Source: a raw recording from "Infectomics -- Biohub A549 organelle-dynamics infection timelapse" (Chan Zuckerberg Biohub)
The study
Live A549 human lung adenocarcinoma cells carrying fluorescent reporters are imaged in 3D over time on Mantis, a combined label-free and light-sheet microscope. With this marker the archive holds 45 fields of dengue-infected cells (MOI 5, five wells) and 9 uninfected fields (one well).

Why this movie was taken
It is one of many fields collected to follow organelles and infection together; it was not chosen for what it shows and may be uneventful. Dengue virus was given at MOI 5. Left panel: light-sheet fluorescence, green = TOMM20 (mitochondria), magenta = pAL40 (viral infection reporter). From general knowledge, not the record, such sensors are anchored in the endoplasmic reticulum and move into the nucleus once the viral protease cuts them. Right panel: label-free phase of the same field, one plane. 67 frames, 30 min apart, from 4 h to 37 h after infection (taking the archive's 'hours post perturbation' as the first frame); 0.227 µm per pixel. Fluorescence is a projection that may miss part of the cells' depth, shown with gamma 0.7 and fixed contrast; bright parts can saturate. Bleaching, drift and focus are uncorrected. Fields of one well can overlap.

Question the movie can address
What happens to the reporter signal, the mitochondria and the cells' appearance over this period, and does it differ between cells?

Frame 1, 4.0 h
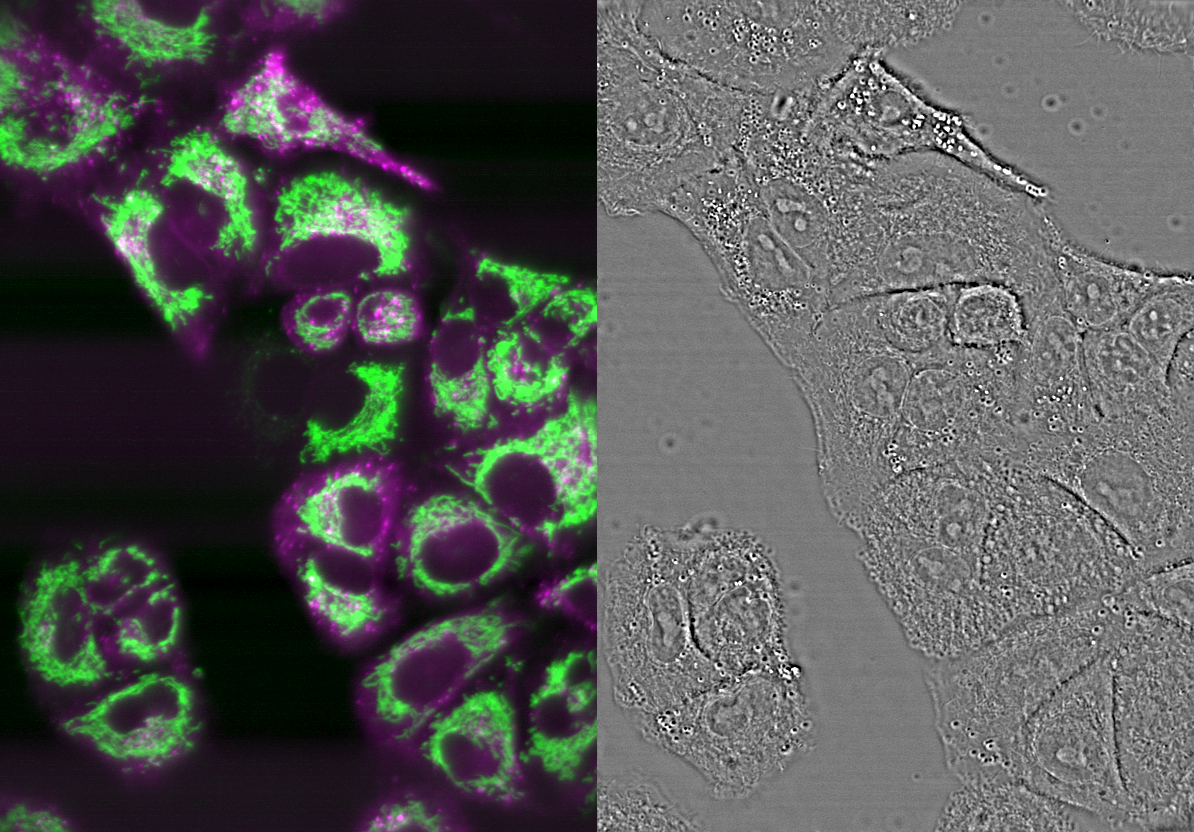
These A549 cells are flat lung epithelial cells growing as an island with a free edge, and so far they look like a working epithelium early in a possible infection. Dengue enters by endocytosis, and its RNA genome is translated at the ER into a polyprotein that the viral NS2B-NS3 protease helps cut. If pAL40 works like similar sensors, that protease would release the reporter from the ER into the nucleus, so nuclear signal would mark viral translation in each cell. In other work the same protease also cleaves mitofusins, and dengue has been reported to both elongate and fragment mitochondria, so TOMM20 on the outer membrane can show which occurs here.

At 4 h most nuclei are darker than the cytoplasm in the reporter channel, with the reporter in a cytoplasmic haze and puncta, so there is no clear sign of cleavage. A faint nuclear tint in a few cells could be ER above or below the nucleus in the projection. TOMM20 outlines dense tubular networks, ringing nuclei or packed to one side. Cells already differ: one barely expresses TOMM20, while a spindly cell at the edge is rich in reporter and refractile vesicles, perhaps stressed or simply migrating. Two small, rounded neighbours may be recent daughters. Phase shows intact nuclei with distinct nucleoli.

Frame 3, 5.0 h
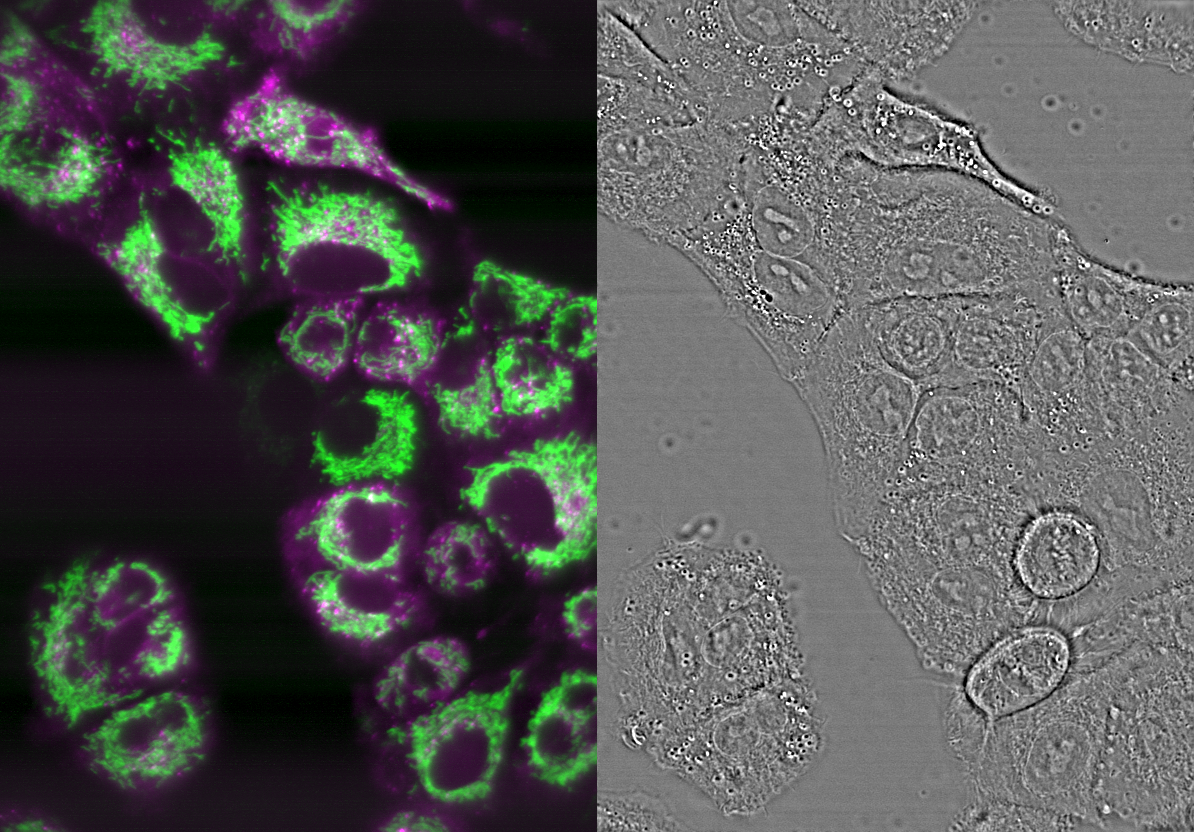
Two neighbouring cells in the lower island have left interphase and are probably in early-to-mid mitosis. At 4.5 h both were flat, with TOMM20 networks around large, clear nuclei; by 5.0 h they are rounded and refractile, their smooth nuclear outlines are gone, and the lower one trails retraction fibres where it stays tethered to its old footprint. Dark, granular material near the centre of the upper cell could be condensed chromosomes.

Their mitochondria now fill the rounded bodies as a sparser, shorter-looking set of tubules. In other work CDK1 activates the fission protein Drp1 at mitosis, so this change need not be viral, although rounding also stacks organelles in the projection. Early death is less likely without visible blebbing.

The two small cells have flattened and spread, with mitochondria reaching outward, supporting the idea that they are recent daughters. Interphase nuclei elsewhere still exclude most reporter, so protease activity is not yet evident and at least some cells seem to be cycling.

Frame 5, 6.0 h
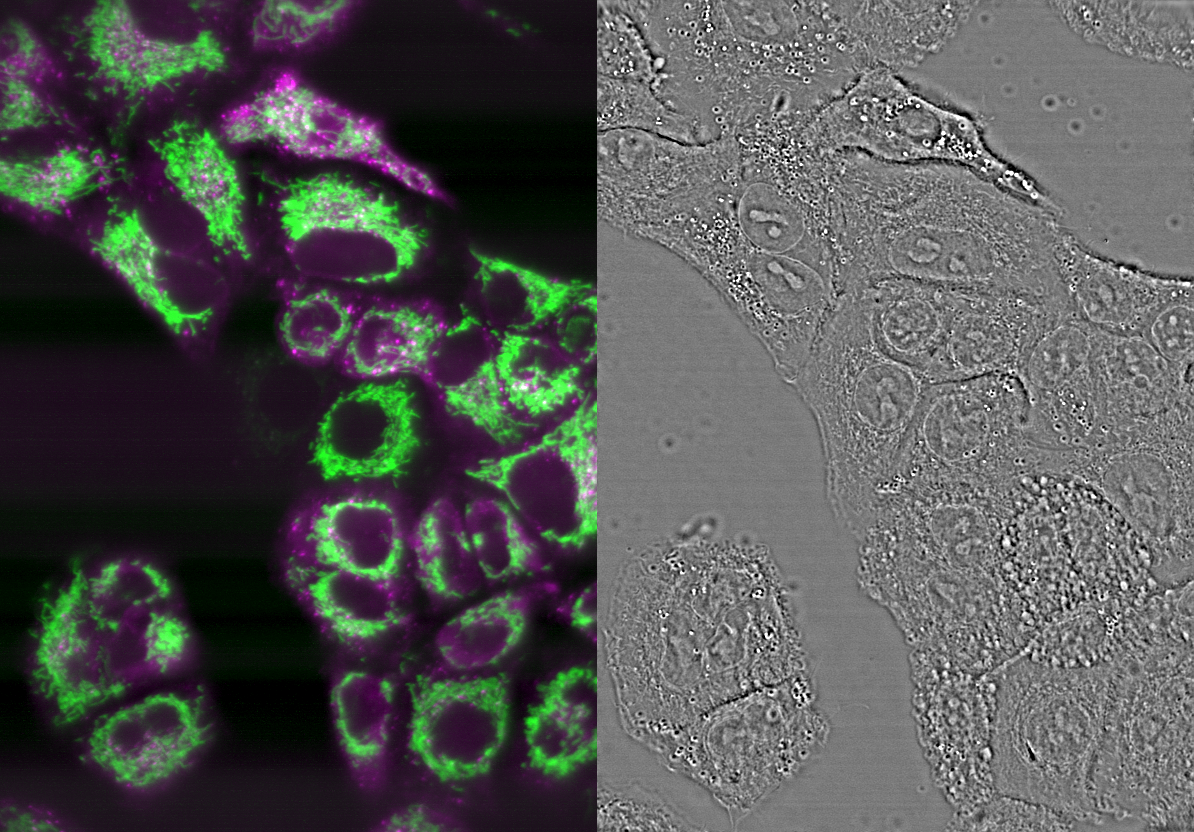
Both rounded cells completed mitosis, confirming the earlier reading and ruling out early death. By 5.5 h each had become two daughters, so anaphase and cytokinesis took less than 30 min. The upper pair lies side by side, and the lower pair has moved apart with a thin strand still between them at 6.0 h, probably an intercellular bridge. The daughters' surfaces are covered in refractile bumps, most likely blebs and folds formed as the cortex relaxes and the cells respread; by 6.0 h they are flatter but still granular.

TOMM20 shows mitochondria shared between all four daughters, already rebuilding tubules around new nuclei. Reporter over some daughter nuclei looks stronger than in neighbours, but it fades in the lowest daughter by 6.0 h. Probably this is ER overlap in thick cells or reporter caught as nuclei reformed, rather than protease cleavage.

In one interphase neighbour, the mitochondrial crescent has spread into a full perinuclear ring, showing normal network remodelling.

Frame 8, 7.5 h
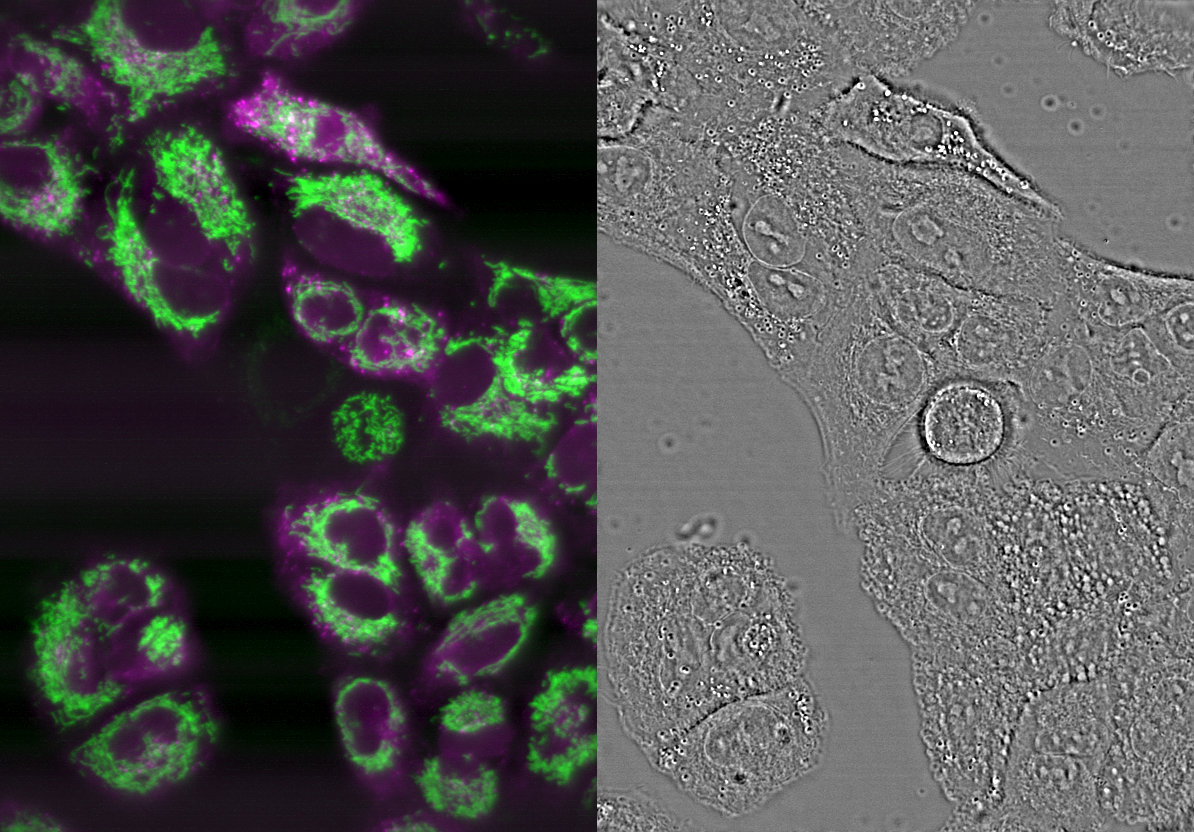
Two more cells enter mitosis, so this part of the island is still cycling and shows no sign of a viral block. In the lower island, a flat interphase cell at 6.0 h has rounded by 6.5 h, with a band of chromosomes visible in phase, probably a metaphase plate, and mitochondria excluded from its centre. It is two daughters by 7.0 h, and by 7.5 h they are flattening, with most mitochondria in caps on opposite sides of the pair.

The TOMM20-rich, reporter-poor cell in mid-island keeps its tubular ring through 7.0 h, then by 7.5 h is a refractile sphere on retraction fibres, its mitochondria scattered as short pieces. That sudden change fits mitotic fission better than viral fragmentation, since earlier daughters have rebuilt tubules.

Beside the spindly edge cell, one interphase cell gathers its mitochondria to one side of the nucleus. Reporter now lies smoothly over the nuclei of the two new lower-island daughters, but it is hardly brighter than their cytoplasm, so it could still be ER overlap in thick cells rather than cleavage. The reporter-poor dividing cell would reveal little about protease activity.

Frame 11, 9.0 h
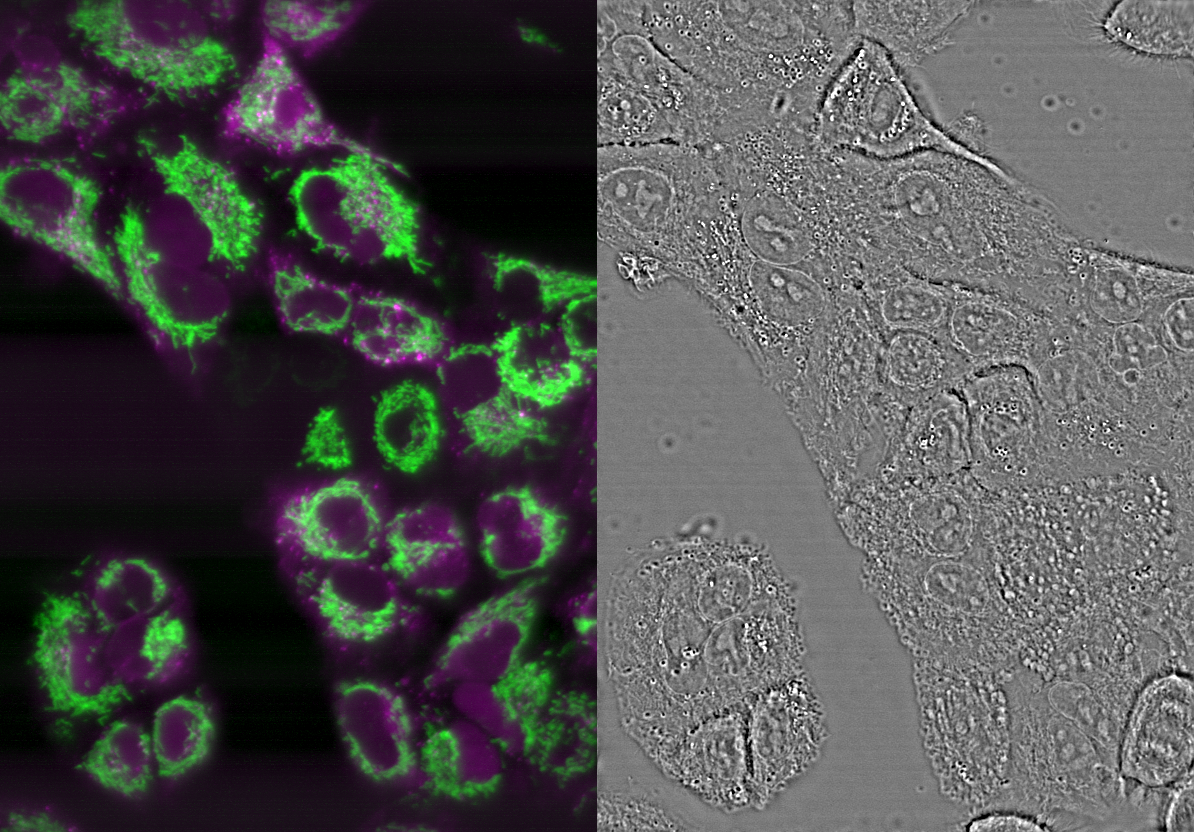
The viral reporter now begins to fill nuclei, the first sign that fits NS2B-NS3 cleavage, while the island keeps cycling. The two lower-island daughters born at 7.0 h show it best: their nuclei become smooth, sharply bounded ovals by 8.5 h, and by 9.0 h are about 1.4 and 1.9 times as bright as their surroundings, with puncta left outside. The left-hand cell of the small colony gains a similar nuclear oval. With a comparable ER-anchored sensor, nuclear entry began about 8 h after dengue infection and mock cells showed none [PMC9640912]. Most other nuclei stay no brighter than their cytoplasm, so cells probably differ in viral translation.

Three cells complete mitosis. The TOMM20-rich cell splits by 8.0 h, confirming that its scattered mitochondria reflected mitosis; its daughters flatten unevenly, one with a full perinuclear ring and the other with a compact cluster. In the small colony, one cell rounds by 8.0 h and is two respreading daughters by 8.5 h. The cell with almost no TOMM20 rounds on retraction fibres at 8.5 h, and by 9.0 h two small nuclei sit in its place. The spindly edge cell shortens into a triangle with a thin tail, which fits migration better than death.

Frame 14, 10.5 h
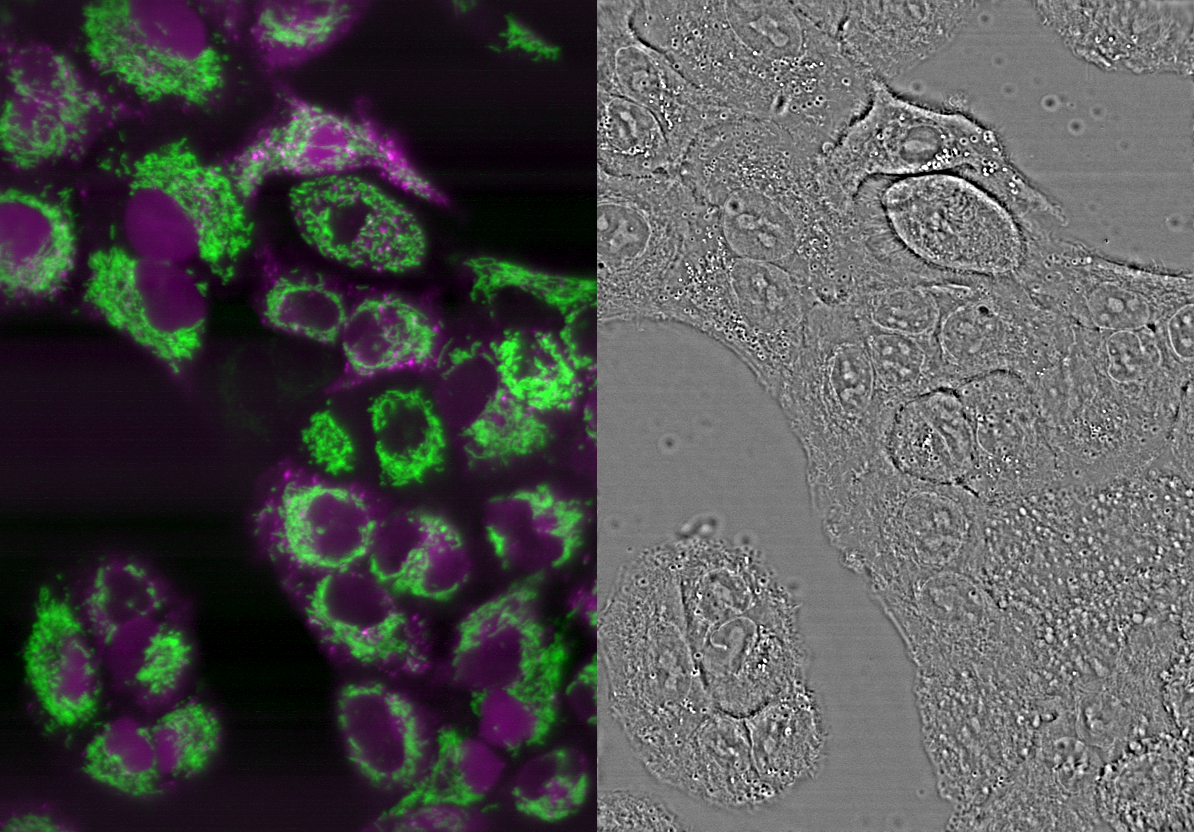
Nuclear reporter, first seen at 8.5 to 9.0 h, now spreads to more cells, which fits advancing NS2B-NS3 cleavage. The two lower-island daughters that filled first are now more than twice as bright in their nuclei as around them. In the adjoining pair of large cells near the upper free edge, the upper nucleus roughly doubles between 8.5 and 10.5 h and the lower one follows more slowly, both becoming smooth, evenly filled ovals. The cell at their left and nuclei in the small colony also gain signal, while several small-nucleus neighbours stay dark. That cell-to-cell difference, and signal sharply bounded by nuclei, argue against a general brightness or focus change. Viral translation is probably more advanced in the positive cells, whose TOMM20 networks remain tubular with no obvious fragmentation.

Beneath the spindly edge cell, its neighbour keeps a perinuclear network through 10.0 h, then by 10.5 h rounds up on retraction fibres with mitochondria dispersed as short pieces around a dark centre, probably early mitosis. Its nucleus already held moderate reporter, so possible early infection has not visibly prevented mitotic entry.

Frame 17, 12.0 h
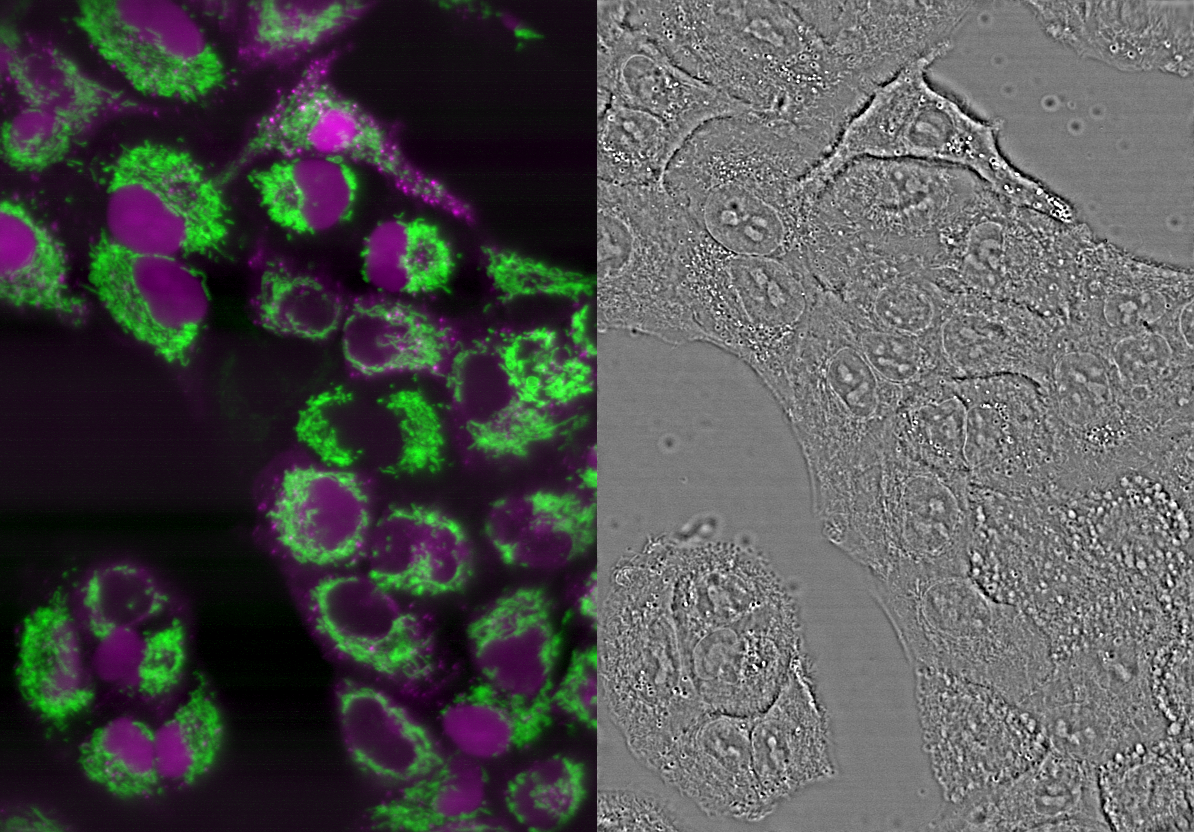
Nuclear reporter keeps accumulating and now spreads to more cells, which fits continuing NS2B-NS3 cleavage followed by nuclear import. The spindly edge cell changes most: its nucleus stands out by 11.5 h and is the brightest in the field by 12.0 h, although puncta remain along its tail, so reporter release is probably incomplete. It still extends processes and keeps a mitochondrial network, so strong signal has not yet meant collapse.

The rounded cell beneath it divides by 11.0 h, confirming mitosis. Both daughters start with patchy nuclear signal and reporter puncta, then fill their nuclei smoothly by 12.0 h as the puncta fade. Probably both inherited infection and cleaved reporter, which re-entered as nuclei rebuilt. Their mitochondria regrow as tubules packed beside each nucleus, one set encircling a clearing that may hold the centrosome and Golgi.

Nuclei in the small colony and lower island also brighten, while the small-nucleus neighbours and the TOMM20-rich daughters stay dark. The latter express little reporter, so their darkness does not exclude infection.

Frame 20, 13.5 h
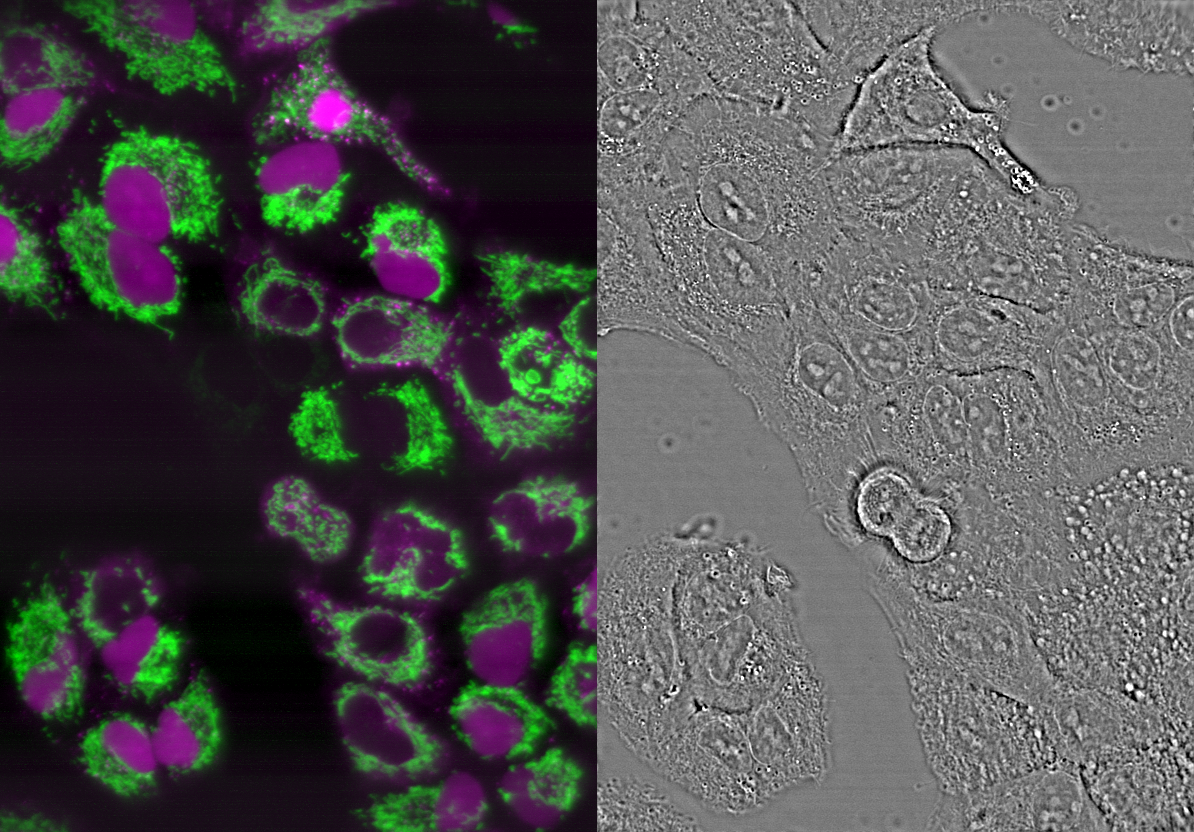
A reporter-positive cell at the island's lower free edge divides, so if its nuclear signal reports protease activity, early infection has not blocked mitosis. Its nucleus brightens through 13.0 h while the cell is still flat. By 13.5 h the cell is a refractile, furrowed pair in cytokinesis, with mitochondria in both halves. The smooth nuclear signal has vanished, most likely because nuclear envelope breakdown let soluble reporter spread through the cytoplasm. This loss does not mean the infection cleared, and re-import into the daughter nuclei would test that.

The spindly cell's nucleus brightens further while reporter puncta thin along its shortening tail, which fits continuing release from an anchored pool. The two daughters beneath it also keep strong nuclear signal and dense tubular networks with central clearings, and the right-hand nucleus becomes indented and lobed. Two small-nucleus neighbours keep cytoplasmic puncta and dark nuclei, so reporter release still differs between adjacent cells.

The clearest mitochondrial abnormality is in a reporter-dark cell: near the right margin, a TOMM20-rich cell has coarse mitochondria with closed rings 2 to 3 µm across. High TOMM20 expression or stress could cause this, and its dark nucleus argues against advanced infection. Positive interphase cells show no obvious fragmentation.

